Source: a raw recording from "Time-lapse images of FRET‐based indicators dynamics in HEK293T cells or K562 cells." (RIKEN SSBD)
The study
Clustered protocadherins are cell-surface adhesion proteins involved in neuronal self-recognition. Two separately transfected populations of live human HEK293T cells were mixed and imaged 24 h later. One expresses mouse protocadherin γB2 with the FRET donor mTurquoise2 in extracellular domain EC1, the other γB2 with the acceptor Venus in EC5. Both lack the intracellular domain and have optimized linkers.

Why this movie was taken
It is one of a set of one-minute close-ups comparing original with optimized linkers and matched with mismatched protocadherin pairs; this is a matched pair. Top, cyan: donor, 405 nm excitation. Bottom, yellow: acceptor excited directly at 515 nm (not a FRET channel). Both show the same 27.6 x 7.2 µm field, one confocal plane, 60x. 60 frames, about 1.06 s apart, 0 to 62.7 s. Between frames 10 (9.6 s) and 11 (10.7 s) a brief full-power 515 nm pulse was aimed at an undrawn circle 2.8 µm wide, about 19% from the left and 44% from the top of each panel, to bleach Venus. In this assay, donor brightening there would indicate FRET. Images are lightly smoothed and enlarged, with fixed contrast and no drift or fading correction; the brightest donor pixels saturate. Temperature is unknown.

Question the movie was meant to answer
Does donor or acceptor signal at the contact change after the pulse, and if so where and for how long?

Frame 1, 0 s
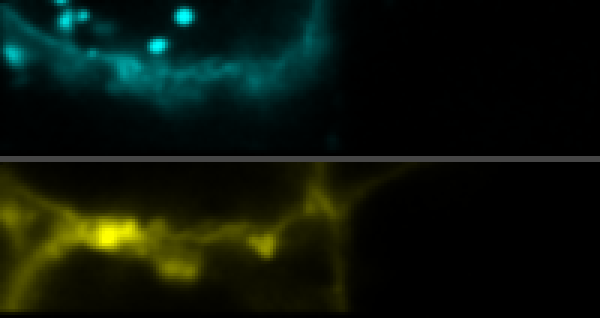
Two HEK293T cell populations meet here through γB2 protocadherin, each carrying half of a FRET pair. In structural work on clustered protocadherins, matching molecules on apposed membranes bind antiparallel through EC1-EC4, while cis contacts near the membrane help link these dimers into a zipper-like array (PMC8901172). Antiparallel binding should bring mTurquoise2 in EC1 of one cell close to Venus in EC5 of its partner, so energy passes from donor to acceptor and the donor dims. Destroying Venus should release that quenching, and later Venus return would report exchange with unbleached protein, apart from any fluorophore that recovers from a dark state.

Before the pulse, the contact is already established. Donor γB2 lines the contact-facing margin of its cell, and acceptor γB2 follows the same ruffled border and continues along neighbouring membranes. Venus is most concentrated in one patch of the contact, the planned target, where donor is also moderately enriched. This fits trans-bound γB2 accumulating there, although folded or overlapping membrane could also brighten the patch, and overlap at this resolution does not prove binding. The donor cell also holds bright round puncta without matching Venus, probably γB2 in secretory or endolysosomal compartments, which should not contribute to trans FRET. One more bright donor body lies about 1.5 µm outside the donor cell's margin, among acceptor membranes, and does carry Venus; it may be an overlapping membrane fold or donor membrane taken up by the acceptor cell.

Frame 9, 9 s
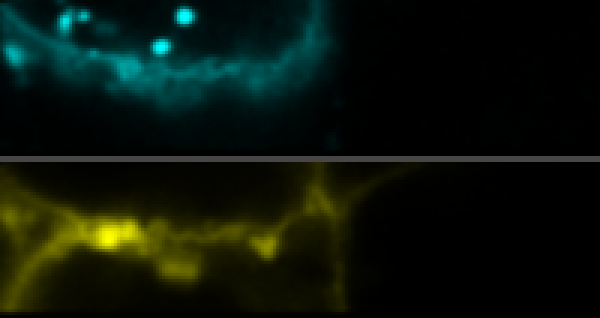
The γB2 contact holds steady through the nine seconds before the pulse. The donor-enriched patch, the ruffled border beside it and the neighbouring Venus-rich folds keep their shapes and positions, so neither cell is visibly spreading or retracting here. That is compatible with a stable adhesive assembly, but an unchanged outline cannot show whether individual molecules are exchanging within it.

Venus dims slightly along the patch and also on membranes away from the donor cell. This widespread loss is probably bleaching by the imaging light rather than γB2 leaving the contact. Donor at the patch shows no clear matching rise, so this is a usable baseline for the pulse.

Inside the donor cell, the bright punctum nearest the contact creeps by about 0.2 µm while others mostly jiggle in place. This suggests vesicles held in crowded cytoplasm or loosely tethered, and none visibly fuses with the contact membrane.

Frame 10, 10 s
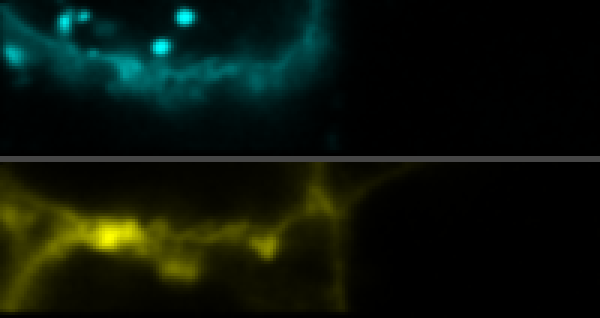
The γB2 contact is essentially unchanged over this roughly one-second step. Venus still fills the target patch at about its previous brightness, with no bleached gap, so the FRET test does not appear to have begun. The label fits the last frame before the pulse, at 9.6 s. Donor γB2 in the patch shows no rise beyond frame-to-frame flicker, as expected if its Venus partners are intact, but this neither supports nor rules out FRET.

The donor-labelled border beside the patch changes texture slightly, probably from small membrane undulations in and out of the confocal plane rather than γB2 redistributing. The bright puncta in the donor cell stay almost in place. Loss of Venus will therefore have to be judged against this intact patch, and any donor rise against these small local fluctuations.

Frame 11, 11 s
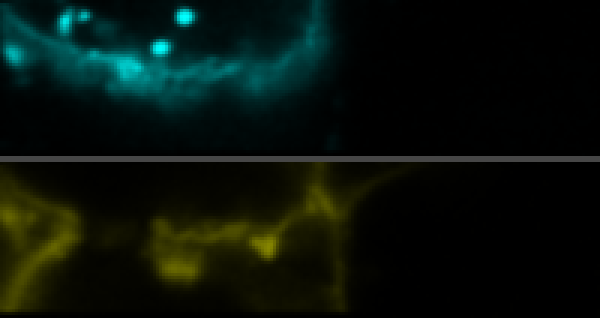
Venus at the contact has been bleached, and the partnered donor responds as FRET predicts. γB2's acceptor signal in the target falls by about 90%, leaving a gap about 3.4 µm wide, while Venus on neighbouring membranes largely persists. Donor γB2 still runs unbroken through the gap, so the protein has lost fluorescence rather than the cells pulling apart.

mTurquoise2 brightens by roughly 28% in the same step, more than ten times its frame-to-frame flicker. The rise covers the whole bleached contact: about 25% in the donor-rich patch and 35-40% around the Venus-rich spot, where donor is sparser. Donor signal along the border beyond the target changes by 4% or less, which argues against a focus shift. The likely cause is that donors bound in trans to Venus-γB2 can no longer pass on their energy, and the larger relative rise beside abundant Venus would mean more of the donors there had an acceptor partner. Because this happens within about a second, with little change in shape, release from quenching is more plausible than delivery of new donor. A bleached Venus product glowing in the donor channel is unlikely to explain it: at mismatched contacts in this series, the same pulse removes about as much Venus yet donor changes by only about 3% or less.

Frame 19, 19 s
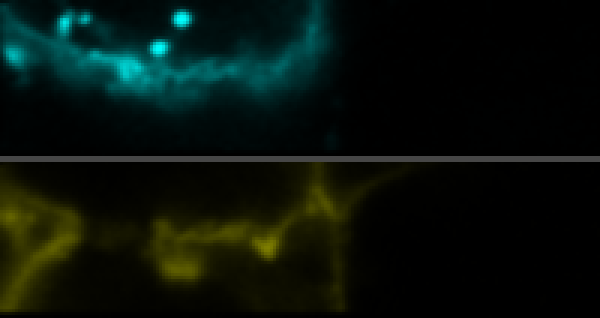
Bleached Venus is hardly replaced at the contact over these eight seconds. The gap keeps its width and fairly sharp edges. A faint haze strengthens inside it within the first two or three seconds, by about 2% of the lost signal, and then levels off. That early timing could reflect a small mobile pool or some Venus returning from a reversible dark state, which can mimic recovery (PMC4169462).

Freely diffusing membrane proteins typically begin refilling a gap this size within seconds, so the slow return suggests γB2 is held back or cut off from supply. These constructs lack the intracellular domain, so anchoring through that tail cannot explain it. γB4 without its intracellular domain still forms ordered arrays between cells (PMC11830823), so extracellular linkage is possible. Matched binding between donor and acceptor cells is not required, however: Venus also returns little over a minute at mismatched contacts in this series. Cis linkage, poor membrane continuity, or bleaching of the contact above and below the focal plane could each slow refilling.

Donor γB2 in the patch stays bright, varying only slightly as the ruffles shift. This persistence fits lasting release from quenching, as partners remain bleached, and makes a momentary focus shift less likely. The donor cell's puncta drift only slightly and none visibly joins the contact, so vesicle delivery has no visible support.

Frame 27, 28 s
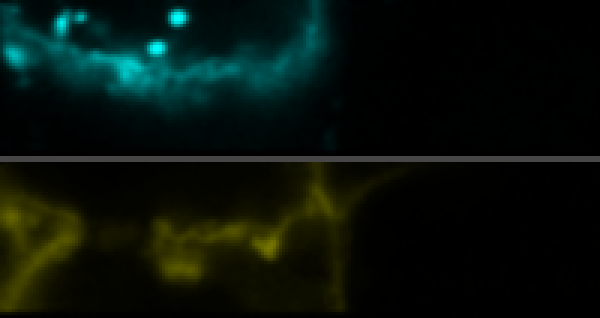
Bleached γB2 still dominates the contact about 18 s after the pulse. The Venus gap keeps its width, and the faint haze inside it does not build up further, nor do its edges visibly soften. Steady lateral inflow should have continued to fill the gap from its sides, so the slight early return was more likely a small mobile fraction or Venus leaving a dark state. Most acceptor γB2 here therefore exchanges slowly. That fits a linked assembly but does not single out trans binding, because restricted membrane continuity or a distant unbleached supply would look the same.

Donor γB2 in the patch stays bright, with at most a slight dimming close to its frame-to-frame flicker. That fits continued relief from quenching: with few fluorescent acceptors arriving, FRET has little chance to resume.

Several of the donor cell's puncta shift together by roughly 0.1-0.2 µm along the contact while the patch barely moves. This probably reflects a small movement of the cytoplasm behind a stable adhesion, not vesicle delivery to it.

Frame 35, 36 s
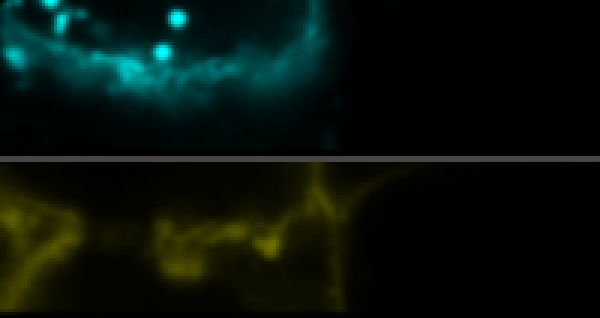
ΓB2 at the contact still shows almost no acceptor exchange about 26 s after the pulse. The Venus gap stays open with similar edges, and its faint haze does not strengthen but fades slightly alongside Venus on neighbouring membranes, probably from imaging bleaching. This further weakens the case for continuing lateral inflow, though it cannot separate γB2 held in a linked assembly from poor membrane continuity. The donor patch stays bright within its usual flicker, so there is no clear sign of quenching resuming.

The main movement is inside the donor cell. The punctum nearest the contact stays put until about 33 s, then shifts roughly 0.3 µm toward the membrane and along it over about two seconds, and pauses. Its neighbour barely moves, so this is probably an individual vesicle escaping a tether or briefly pulled by a motor, rather than bulk cytoplasmic flow. It remains compact and bright, with no visible fusion. Another punctum enters the field deeper in the cell at about 30 s.

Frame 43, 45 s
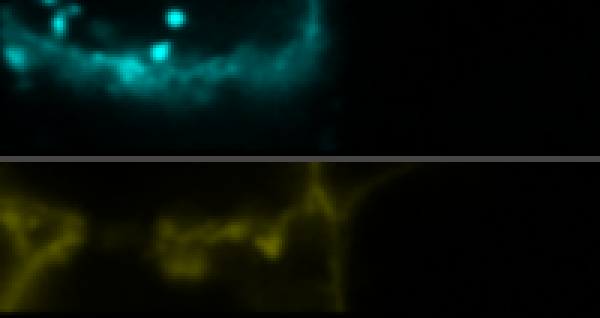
ΓB2 at the contact remains almost unexchanged about 35 s after the pulse. The Venus gap is still nearly empty. The bright folds on both sides creep by only about 0.1 µm or less in the same direction, so the membrane moved slightly without fluorescent γB2 filling the gap. Venus also dims a little on membranes away from the target, so imaging bleaching could hide a very small inflow, but not substantial recovery. The donor patch stays bright within its flicker, as expected if its bound partners are still bleached and FRET has not resumed.

Inside the donor cell, the punctum that stepped toward the membrane stays close to it but slides back along the contact by about 0.2 µm, so its earlier jump did not become sustained transport. It bulges away from the contact at 41 s, and by about 43 s it is round with a small separate body roughly 0.8 µm away, between it and its neighbour. That body is nearly gone at 44 s, and the punctum is stretched the same way again at 45 s. A small vesicle or tubule may be leaving, touching or reattaching to it, or simply passing through focus. The punctum stays bright, with no visible fusion.

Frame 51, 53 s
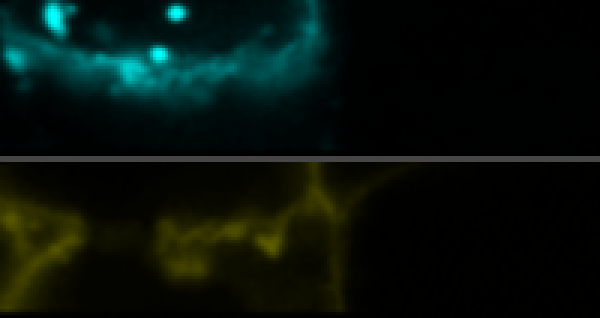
ΓB2 at the contact is still barely exchanging about 43 s after the pulse. The Venus gap keeps its width, and its faint haze looks slightly more even but no brighter, so any mobile acceptor remains a small fraction. The donor patch shows no sustained dimming, consistent with partners remaining bleached and little FRET resuming.

The clearest activity is vesicle traffic inside the donor cell. The bright punctum that has lain at the edge of the imaged field since about 30 s advances between 48 and 50 s and reaches another beside the donor cell's margin. The two then appear as one elongated body that persists to 53 s. Two γB2-carrying compartments are probably touching, but one could simply overlie the other below the resolution limit, and an outline this blurred cannot show docking or fusion. The punctum nearest the contact, stretched at 45 s, is round again by about 47 s and stays beside the membrane, so the stretch was transient and no delivery is visible.

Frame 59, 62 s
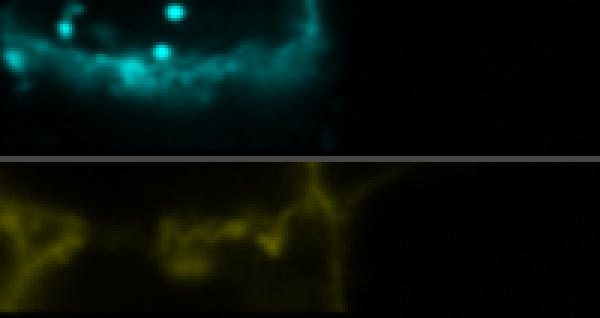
ΓB2 at the contact remains almost unexchanged about 51 s after the pulse. The Venus gap is still open at its original width of about 3.4 µm, although its edges have crept together some 0.3 µm along the contact since the pulse. Only a faint haze remains inside, and Venus outside, still fading under the imaging light, is now down by about a quarter since the pulse. The donor patch stays bright within its flicker. This fits donor γB2 released from quenching and acceptor γB2 exchanging little, while leaving open whether protein linkage or limited membrane continuity slows refilling.

Inside the donor cell, the paired compartments come apart. They are still joined at about 55 s, lie about 1 µm apart at 56 s, and one then leaves deeper into the cytoplasm by about 58 s, probably pulled by a motor. Both emerge as distinct bright bodies, so they were briefly touching or simply overlapping. The punctum nearest the contact only wobbles, with no visible delivery.

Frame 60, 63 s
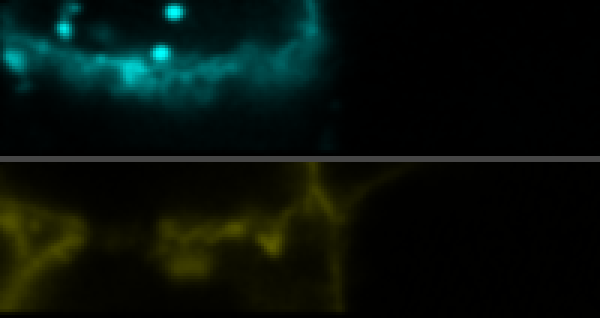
ΓB2 at the contact does not visibly change over this last second. The Venus gap stays open with the same edges and only a trace of haze inside. The donor patch keeps its raised brightness, and its slight change in outline is no larger than the usual membrane flicker. The punctum nearest the contact shifts by no more than about 0.1 µm, within its earlier wobble.

The movie therefore ends about 52 s after the pulse with both responses still in place: acceptor lost across the target, and donor brighter across the whole bleached contact, still by about a quarter. The simplest reading is that an appreciable share of the donor emission there was being quenched by trans-bound Venus-γB2, and that few fluorescent partners have since replaced the bleached ones. The lifetime of individual bonds remains unknown, because molecules could unbind and rebind bleached neighbours within the patch without restoring either signal.

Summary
ΓB2 protocadherins on two HEK293T cells meet at an established contact. In structural work, matching molecules bind antiparallel in trans and cis contacts link them into arrays (PMC8901172), which should bring mTurquoise2 in EC1 close to Venus in EC5 of the partner. From 0 to 9.6 s the contact was steady, with both proteins enriched near the target and only slight, widespread Venus fading. By 11 s Venus had fallen by about 90% across about 3.4 µm, while donor γB2 still ran through the gap and brightened by about 28%, as expected if donors quenched by trans-bound partners were released. Venus regained only a faint haze, within two or three seconds, and did not build up further; donor stayed raised to 63 s. Most acceptor γB2 therefore exchanged little over 52 s, for reasons the movie cannot settle. Inside the donor cell, bright compartments moved independently: one shifted toward the contact between about 33 and 35 s, and two met at about 50 s and separated by 56 s. None visibly fused with the contact.

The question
Yes, both signals change at the contact. Venus disappears across the target between the frames at 9.6 and 10.7 s (compare 0 and 11 s), and the gap remains at 28, 53 and 63 s with only a trace of return. Donor rises in the same step across the whole bleached contact, by about 25% in the donor-rich patch and 35-40% around the former Venus maximum, and is still raised by about a quarter at the end, so both changes last at least 52 s. Donor beyond the target changes by 4% or less at the pulse, which argues against a focus shift. FRET is the best-supported cause: two other matched contacts in the series brighten by 29-33%, whereas three mismatched contacts, bleached about as deeply, change by only 2-3%. A 28% rise corresponds to an apparent FRET efficiency near 22%, provisional until measured on raw intensities.

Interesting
1. Acceptor γB2 hardly refills the gap although it lacks its intracellular domain: only about 2% of the lost Venus returns after allowing for imaging fading. Matched trans binding need not be the reason, because mismatched contacts in the series regain only about 4-13%, against 2-8% at matched ones. Cis linkage, limited membrane continuity or bleaching through the depth of the contact could each contribute. Slow refilling is clear; its cause is not. Test by bleaching Venus-γB2 on free membrane and in cis- or trans-interface mutants, with a membrane dye to check continuity.

2. Donor brightens relatively more around the Venus-rich spot than in the donor-rich patch. More of the sparse donors there may have had an acceptor partner, although a small Venus-related contribution to the donor signal could add to it. Confidence is low to moderate in one plane. Test with donor lifetime imaging and controlled donor-to-acceptor ratios.

3. Bright compartments inside the donor cell lack matching Venus and show one brief step, a small satellite body at about 43 s and one transient meeting. They may be endosomes or secretory vesicles using motors. The movements are clear, but identity and motor use are guesses. A further donor body outside the donor cell's margin does carry Venus and could be donor membrane taken up by the acceptor cell, or just a fold. Test with Rab5, Rab11 and LAMP1 markers, surface labelling of γB2 and nocodazole.

